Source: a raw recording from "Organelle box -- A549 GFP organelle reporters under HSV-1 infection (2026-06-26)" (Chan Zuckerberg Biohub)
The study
Live A549 human lung adenocarcinoma cells, each well carrying one GFP-tagged organelle marker, are left uninfected or infected with mCherry-tagged herpes simplex virus 1 (HSV-1) at MOI 3 and imaged on a spinning-disk confocal every 3 h.

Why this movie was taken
It is one field of a systematic collection, not chosen for what it shows. This is infected well C6, marker CLTA; the same marker was filmed in 32 infected fields (wells B6, C6) and 9 uninfected fields (well A6). Four panels show one field: top left, GFP-CLTA (clathrin-coated vesicles), maximum projection that may not span the cells' whole depth; top right, label-free phase reconstructed from brightfield, one plane; bottom left, the virus's mCherry, which fills infected cells, one plane; bottom right, Hoechst (DNA), one plane. Seven frames, at 0, 3, 6, 9, 12, 15 and 18 h after virus was added; 0.352 µm per pixel. Fluorescence is shown at gamma 0.7 with fixed contrast, and the brightest parts can saturate. Bleaching, drift and focus are not corrected. Cells can move, divide or detach unseen between frames.

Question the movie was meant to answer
Do the clathrin marker, cell shape, nuclear DNA and viral mCherry signal change over 18 h after virus addition, and if so how and when?

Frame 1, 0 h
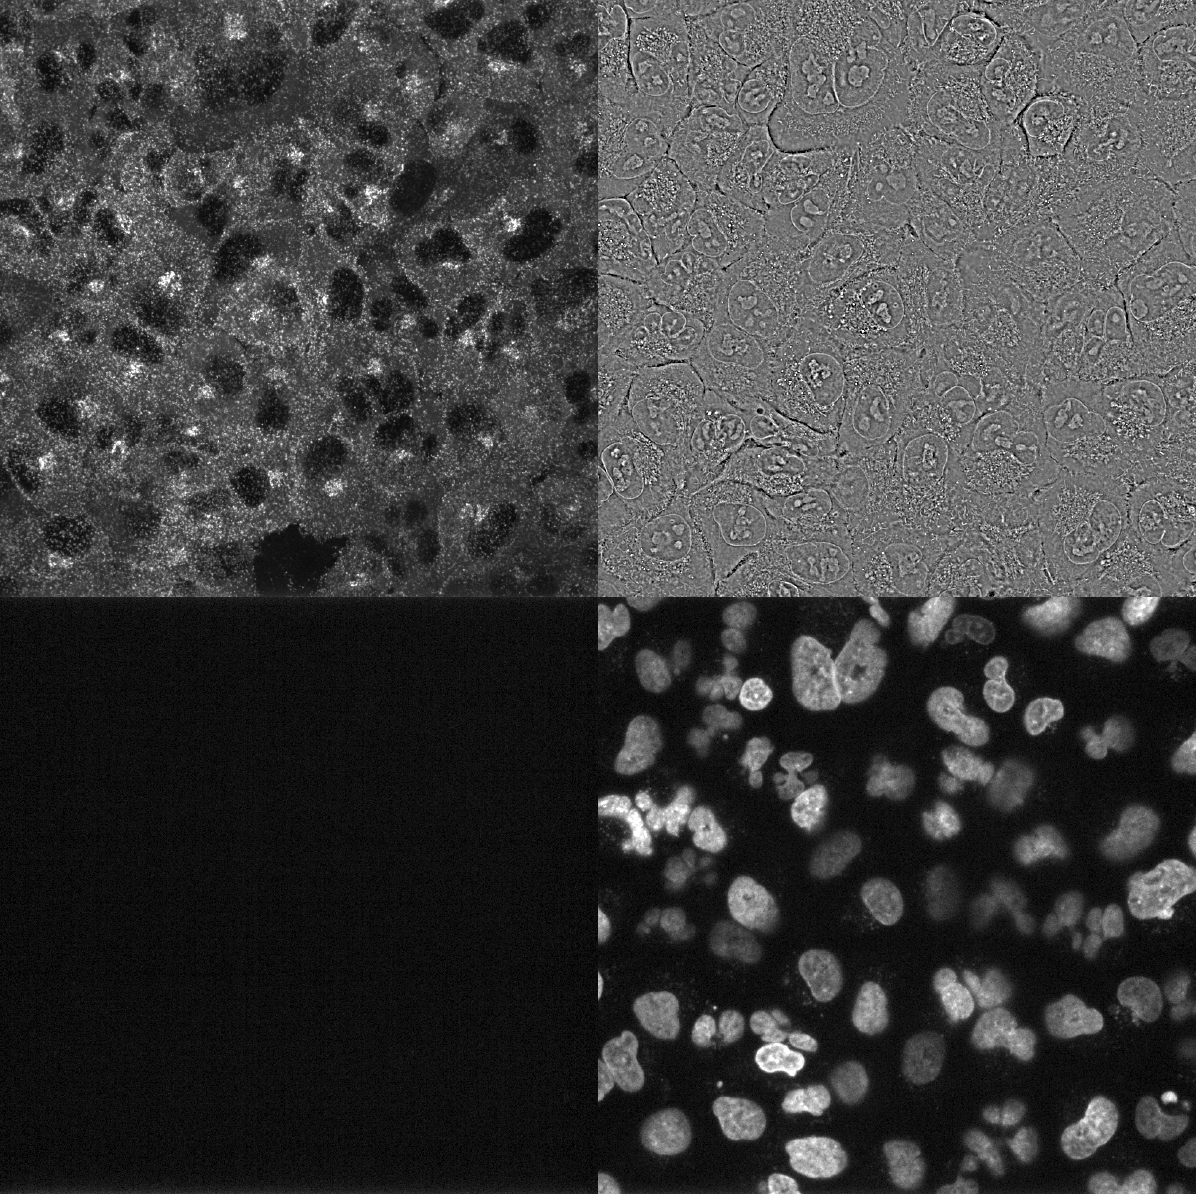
These A549 lung epithelial cells form a nearly confluent sheet, and their clathrin machinery is working while HSV-1 has only just been added. Clathrin light chain A, tagged here with GFP, associates with heavy chain in the triskelions that build coats. In other cells, these coats form pits at the plasma membrane for endocytosis and buds on the trans-Golgi network and endosomes for sorting. Both pools seem present: fine CLTA puncta are scattered across each cell, including over nuclei because the projection stacks depths, and dense clusters beside many nuclei are probably trans-Golgi and endosomal coats. The haze between them is likely unassembled clathrin. One sharply bounded CLTA-negative patch contains a Hoechst-stained nucleus, so it is probably a non-expressing cell rather than a gap.

Viral mCherry is at background, as expected before viral gene expression; this cannot show which cells have taken up virus. Phase shows flat, spread cells with clear nuclear outlines and prominent nucleoli. Many nuclei are already lobed or split into several bodies, so that irregularity cannot later be credited to infection. HSV-1 replicates its DNA in the nucleus and acquires its final envelope from trans-Golgi or endosomal membranes, so the experiment asks whether clathrin organization, chromatin and cell shape change as viral expression begins.

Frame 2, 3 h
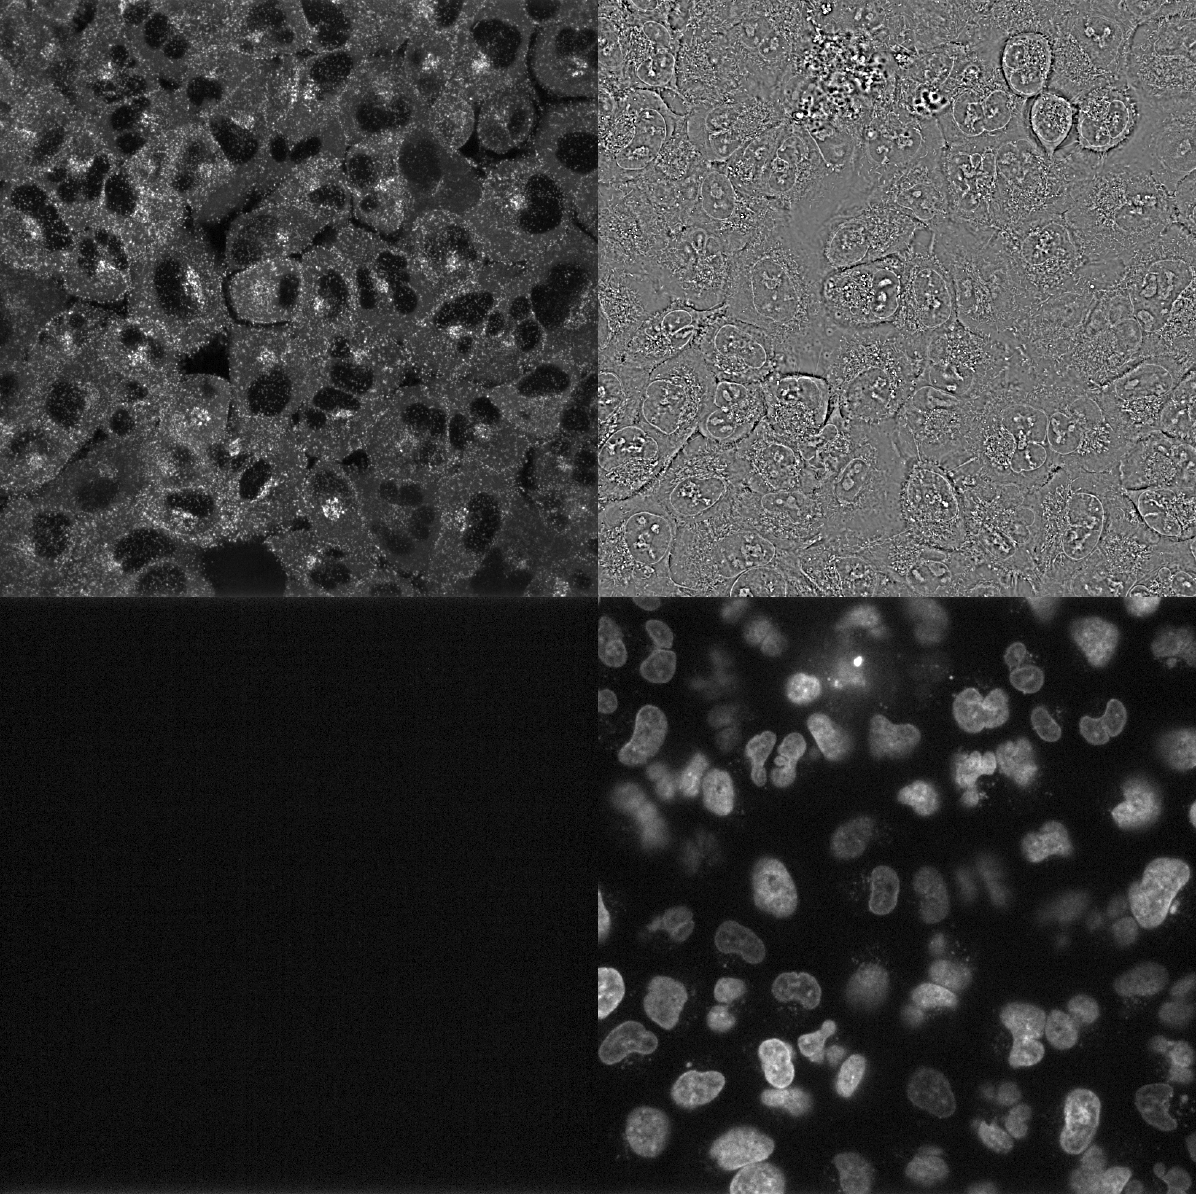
The sheet is still in the stage before detectable viral reporter expression: mCherry remains at background. HSV-1 usually starts immediate-early transcription within hours of entry, so infection may be under way unseen, with reporter protein still too scarce or immature to detect. The clathrin machinery keeps its two-pool arrangement, with CLTA puncta scattered through the cytoplasm and dense clusters beside nuclei. The puncta and haze look somewhat weaker, but bleaching or a change in focus could explain that.

Some cells have pulled in their edges, opening narrow CLTA-poor gaps and gaining strong phase borders. This may be early loss of adhesion or ordinary crawling. One cell has probably died: granular debris with a small, intensely Hoechst-bright body now lies where two large apposed nuclei sat, though it could have drifted in. CLTA-positive cytoplasm still covers that spot, so neighbours may lie beneath or have spread in. At 3 h, without mCherry, this death cannot be credited to the virus. The other nuclei show no consistent chromatin change.

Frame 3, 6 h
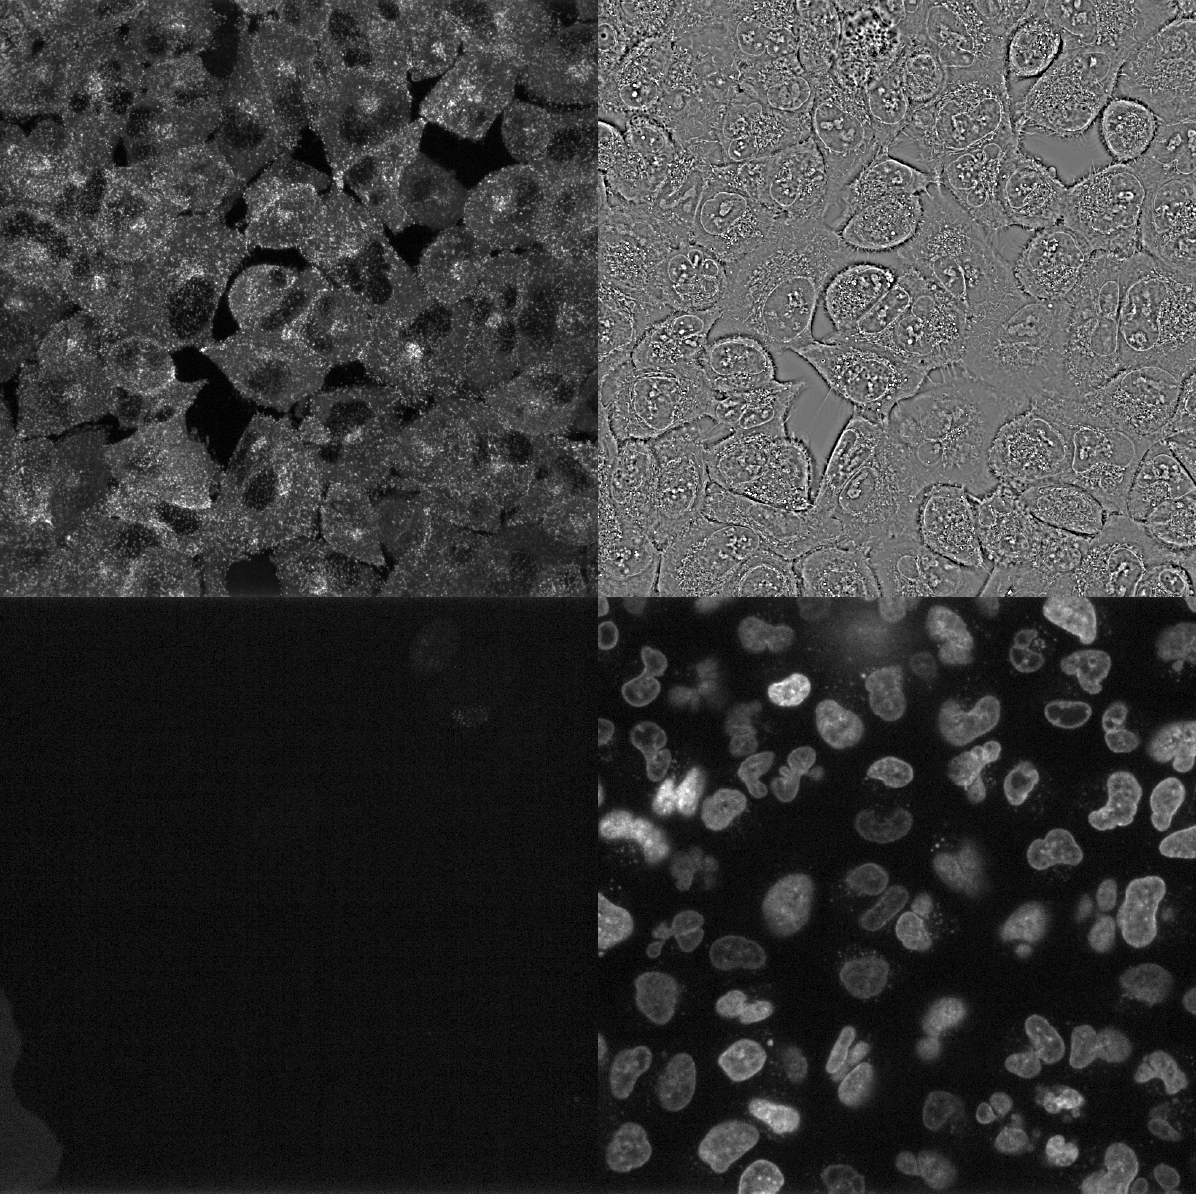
Viral gene expression has become detectable in a few cells: mCherry faintly fills one cell at the field's edge, while two others, near a newly opened gap, carry weaker signal. Those two weak cells contain nuclei whose Hoechst stain is now cleared from the interior and drawn to the rim, and fine mCherry granules lie within these cleared interiors. In other HSV-1 infections, growing replication compartments push host chromatin aside like this from about 4 h (PMC6832731), so that is the likely cause here. Roughly a fifth of nuclei now have dimmed centres, against almost none at 0 h, and most of them lack visible mCherry, perhaps because reporter lags behind; the edge cell's nucleus, however, looks ordinary, so the two readouts are not strictly coupled.

The sheet is also losing cohesion. Cells have retracted into angular or rounded shapes with strong phase borders, widening the gaps, mostly in cells without visible mCherry. Cytoskeletal and adhesion changes early in infection probably contribute, but motility remains possible. CLTA puncta persist, while the juxtanuclear clusters look less compact and nuclei less clearly excluded; clathrin may be redistributing, although thicker cells or altered focus in the projection could produce both.

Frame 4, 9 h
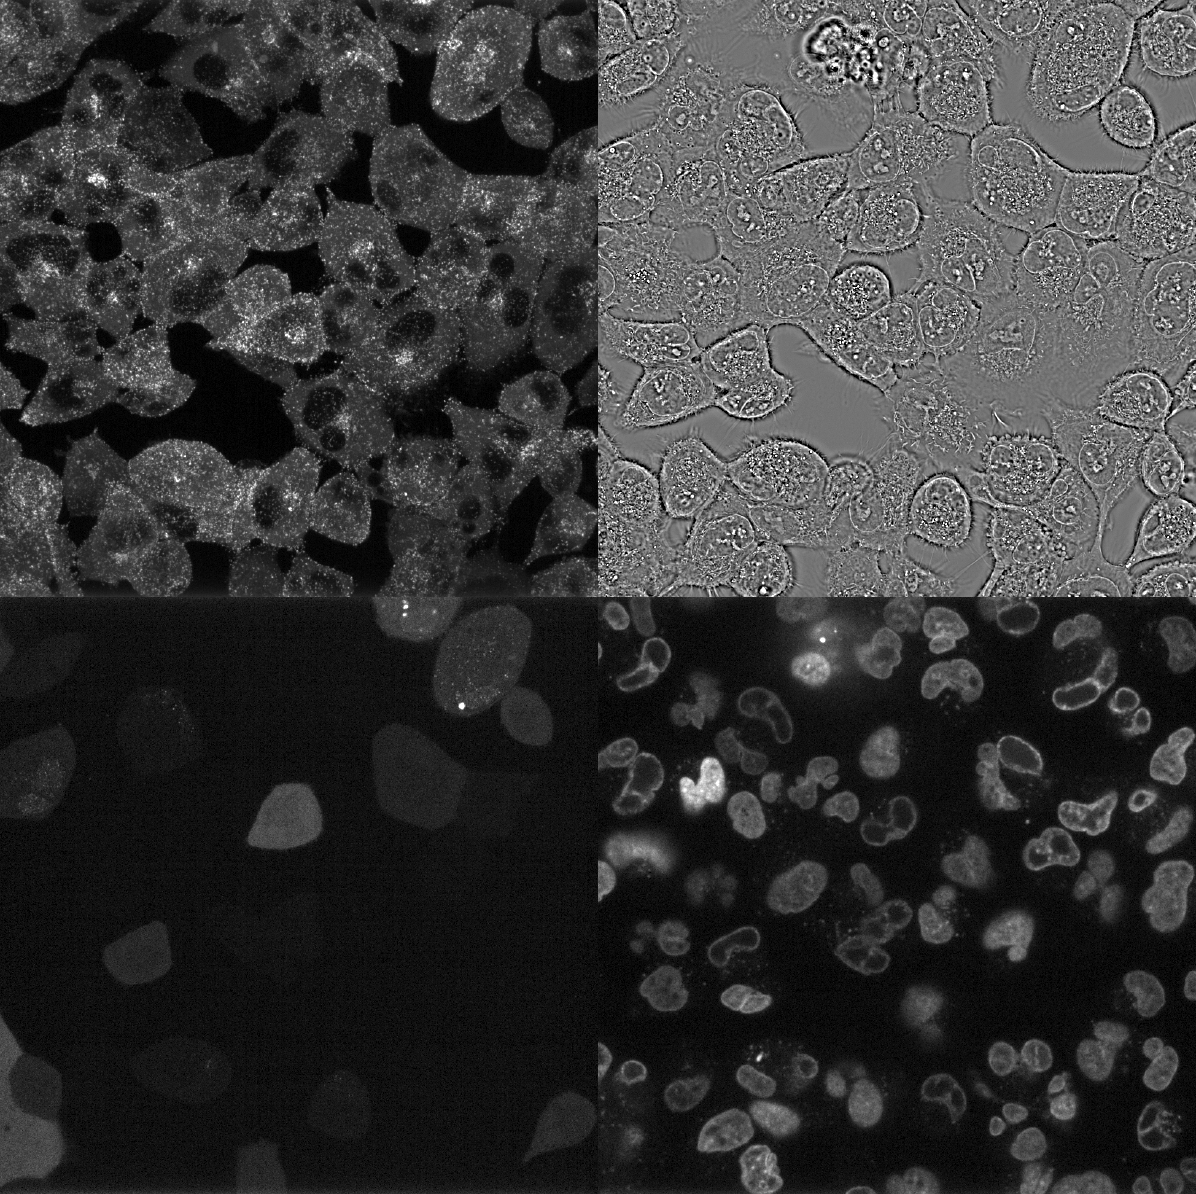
Viral gene expression has spread through the sheet but remains asynchronous: mCherry now fills more than a dozen cells, from barely visible to bright. The nuclear change advances with it. Most clearly mCherry-positive cells have Hoechst stain reduced to a thin rim around a dark interior, probably because enlarging replication compartments press host chromatin to the envelope, while most mCherry-negative neighbours keep filled nuclei. This tighter match suggests that many hollow, reporter-negative nuclei at 6 h reflected reporter lag. Brightness and hollowing still do not scale together, as faint cells can be fully hollow. Nuclei sharing one cytoplasm are not synchronised either: in a large multinucleate cell, one nucleus is hollow and packed with mCherry granules while another is still filled. Replication compartments therefore probably grow nucleus by nucleus.

Retraction has widened the gaps to about a sixth of the field. That same cell, angular and only weakly mCherry-positive at 6 h, is now a brighter, smooth oval, consistent with virus-driven loss of adhesion, though mCherry-negative cells retract too. CLTA puncta persist everywhere. The oval cell has several scattered CLTA clumps, possibly a dispersing trans-Golgi, whereas some mCherry-negative cells keep compact clusters, weakening the earlier suggestion of sheet-wide clathrin redistribution.

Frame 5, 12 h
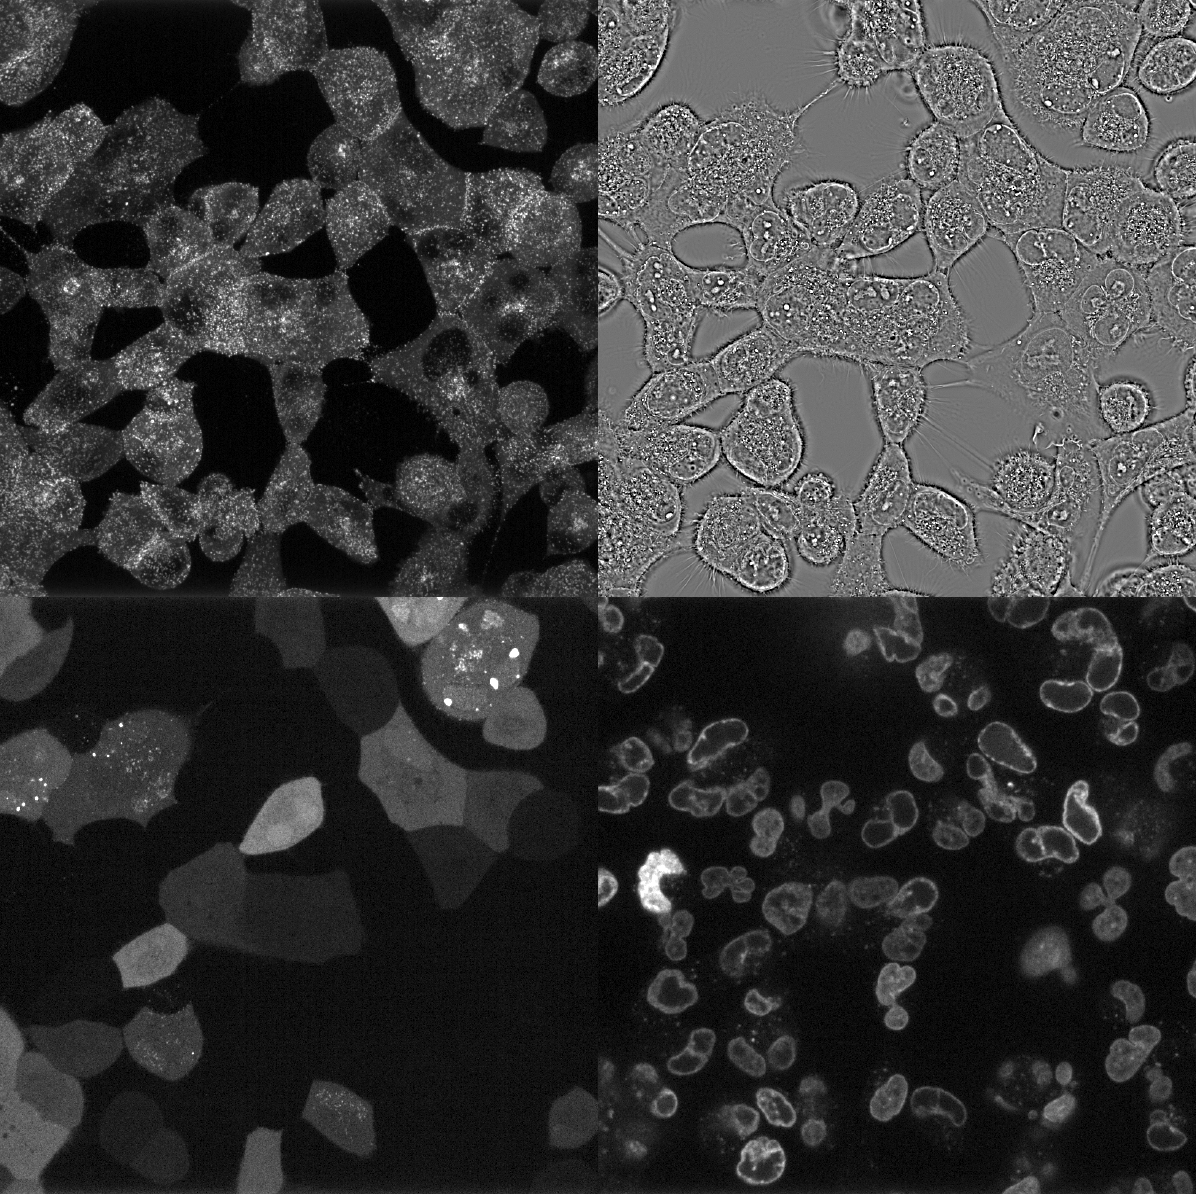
Viral gene expression has accelerated: mCherry now fills roughly twice as many cells as at 9 h, covering about half of the cell area against a sixth before, and most earlier-positive cells are brighter. More nuclei have Hoechst-stained rims around cleared interiors, consistent with expanding replication compartments. Several infected cells also hold intense mCherry granules. In the big multinucleate cell the largest granules lie inside nuclei, against the chromatin rim, while a cloud of smaller ones sits in the cytoplasm its nuclei surround. The nuclear set cannot be lysosomal; it resembles the nuclear aggregates formed by some fluorescently tagged capsid proteins in other HSV-1 strains, many of which lack capsids (PMC3432071). The tagged viral product is not stated here, so mCherry cannot identify either set as virus particles.

The sheet is now a network of cells joined by narrow contacts. Cells have withdrawn from large areas, leaving fine, straight retraction fibres where their edges probably remain anchored, and the earlier dead-cell debris has gone. The big cell that was a smooth oval at 9 h has spread into a broader, angular shape, so its rounding was not a lasting loss of adhesion.

CLTA puncta persist throughout. One flat mCherry-negative cell keeps a compact juxtanuclear cluster and filled nucleus, while many infected cells show more scattered CLTA. Some infected cells retain central clusters, so clathrin dispersal seems at most partial.

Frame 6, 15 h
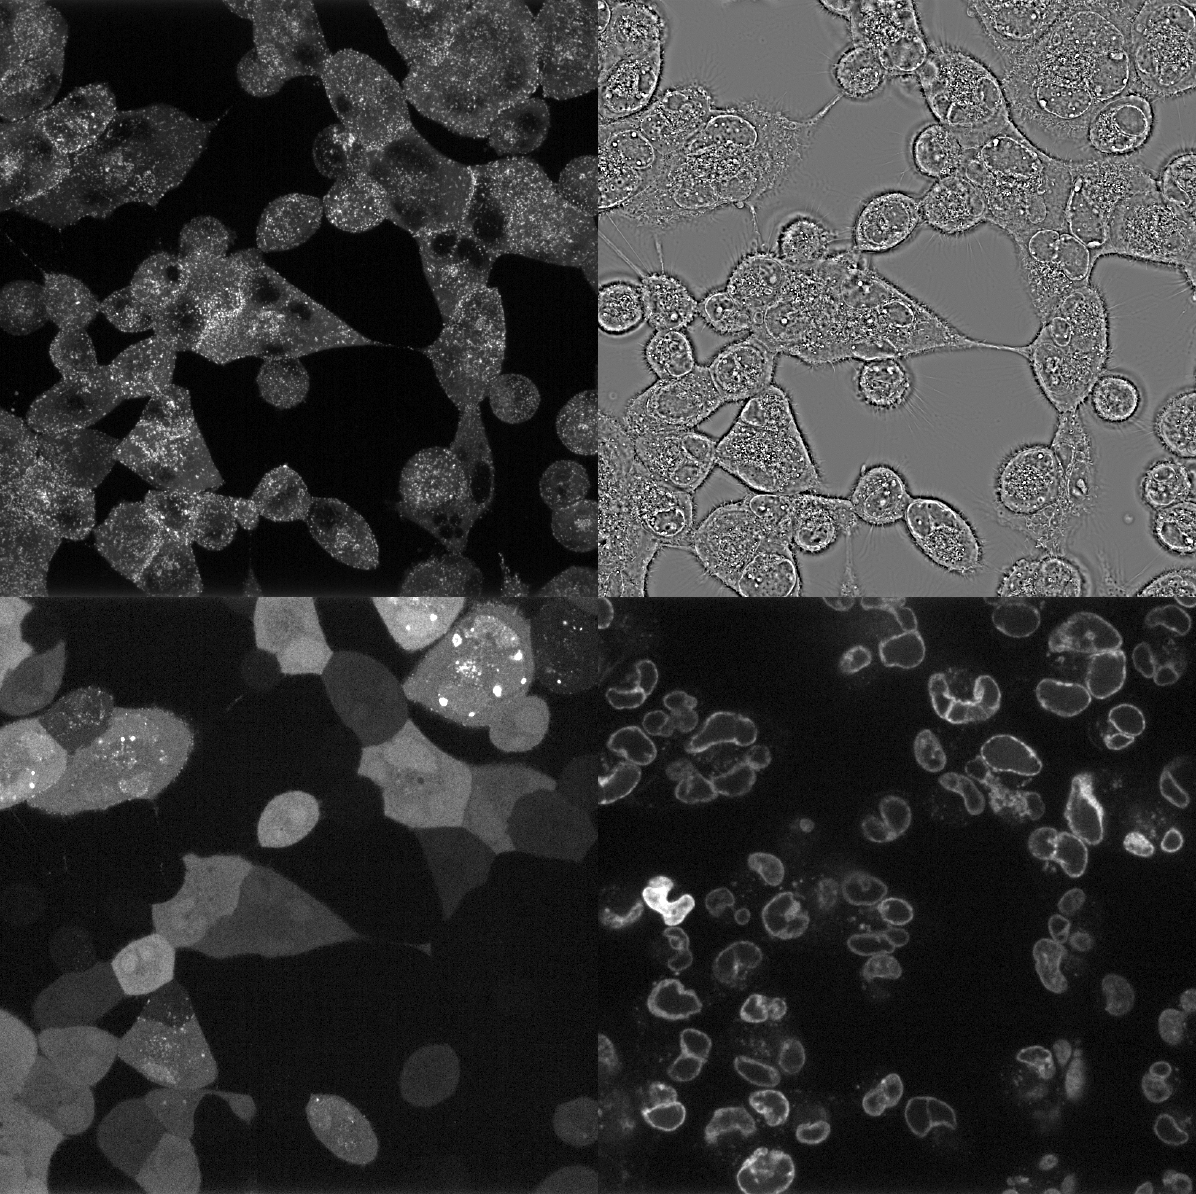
Viral gene expression is still building: mCherry has brightened in most cells that already carried it, including the two joined central cells, and several formerly dark cells now glow faintly, bringing mCherry to about three quarters of the cell area. The big multinucleate cell keeps a similar set of large mCherry granules, the biggest still against the inner edge of its nuclei, so this cell gains diffuse reporter more clearly than new granules. Hoechst is now confined to a rim, sometimes with partitions, in most mCherry-positive nuclei, consistent with replication compartments occupying the interior.

The network is breaking into clumps. One central cell has drawn into a wedge, tied to a neighbour by a single thin tether, and cells beside the gaps have become near-spheres. Several spheres have little or no mCherry, so reporter level does not predict rounding; early infection or lost neighbour contacts could explain it. One dark sphere has a uniformly Hoechst-bright nucleus that has shrunk since 12 h instead of hollowing, possibly a stressed or dying cell without advanced replication compartments.

CLTA puncta persist and stand out more sharply, including along cell margins and the border between the central pair, while compact juxtanuclear clusters are rarer. Coats therefore still assemble, with central pools probably more dispersed, although rounding and focus also alter the projection.

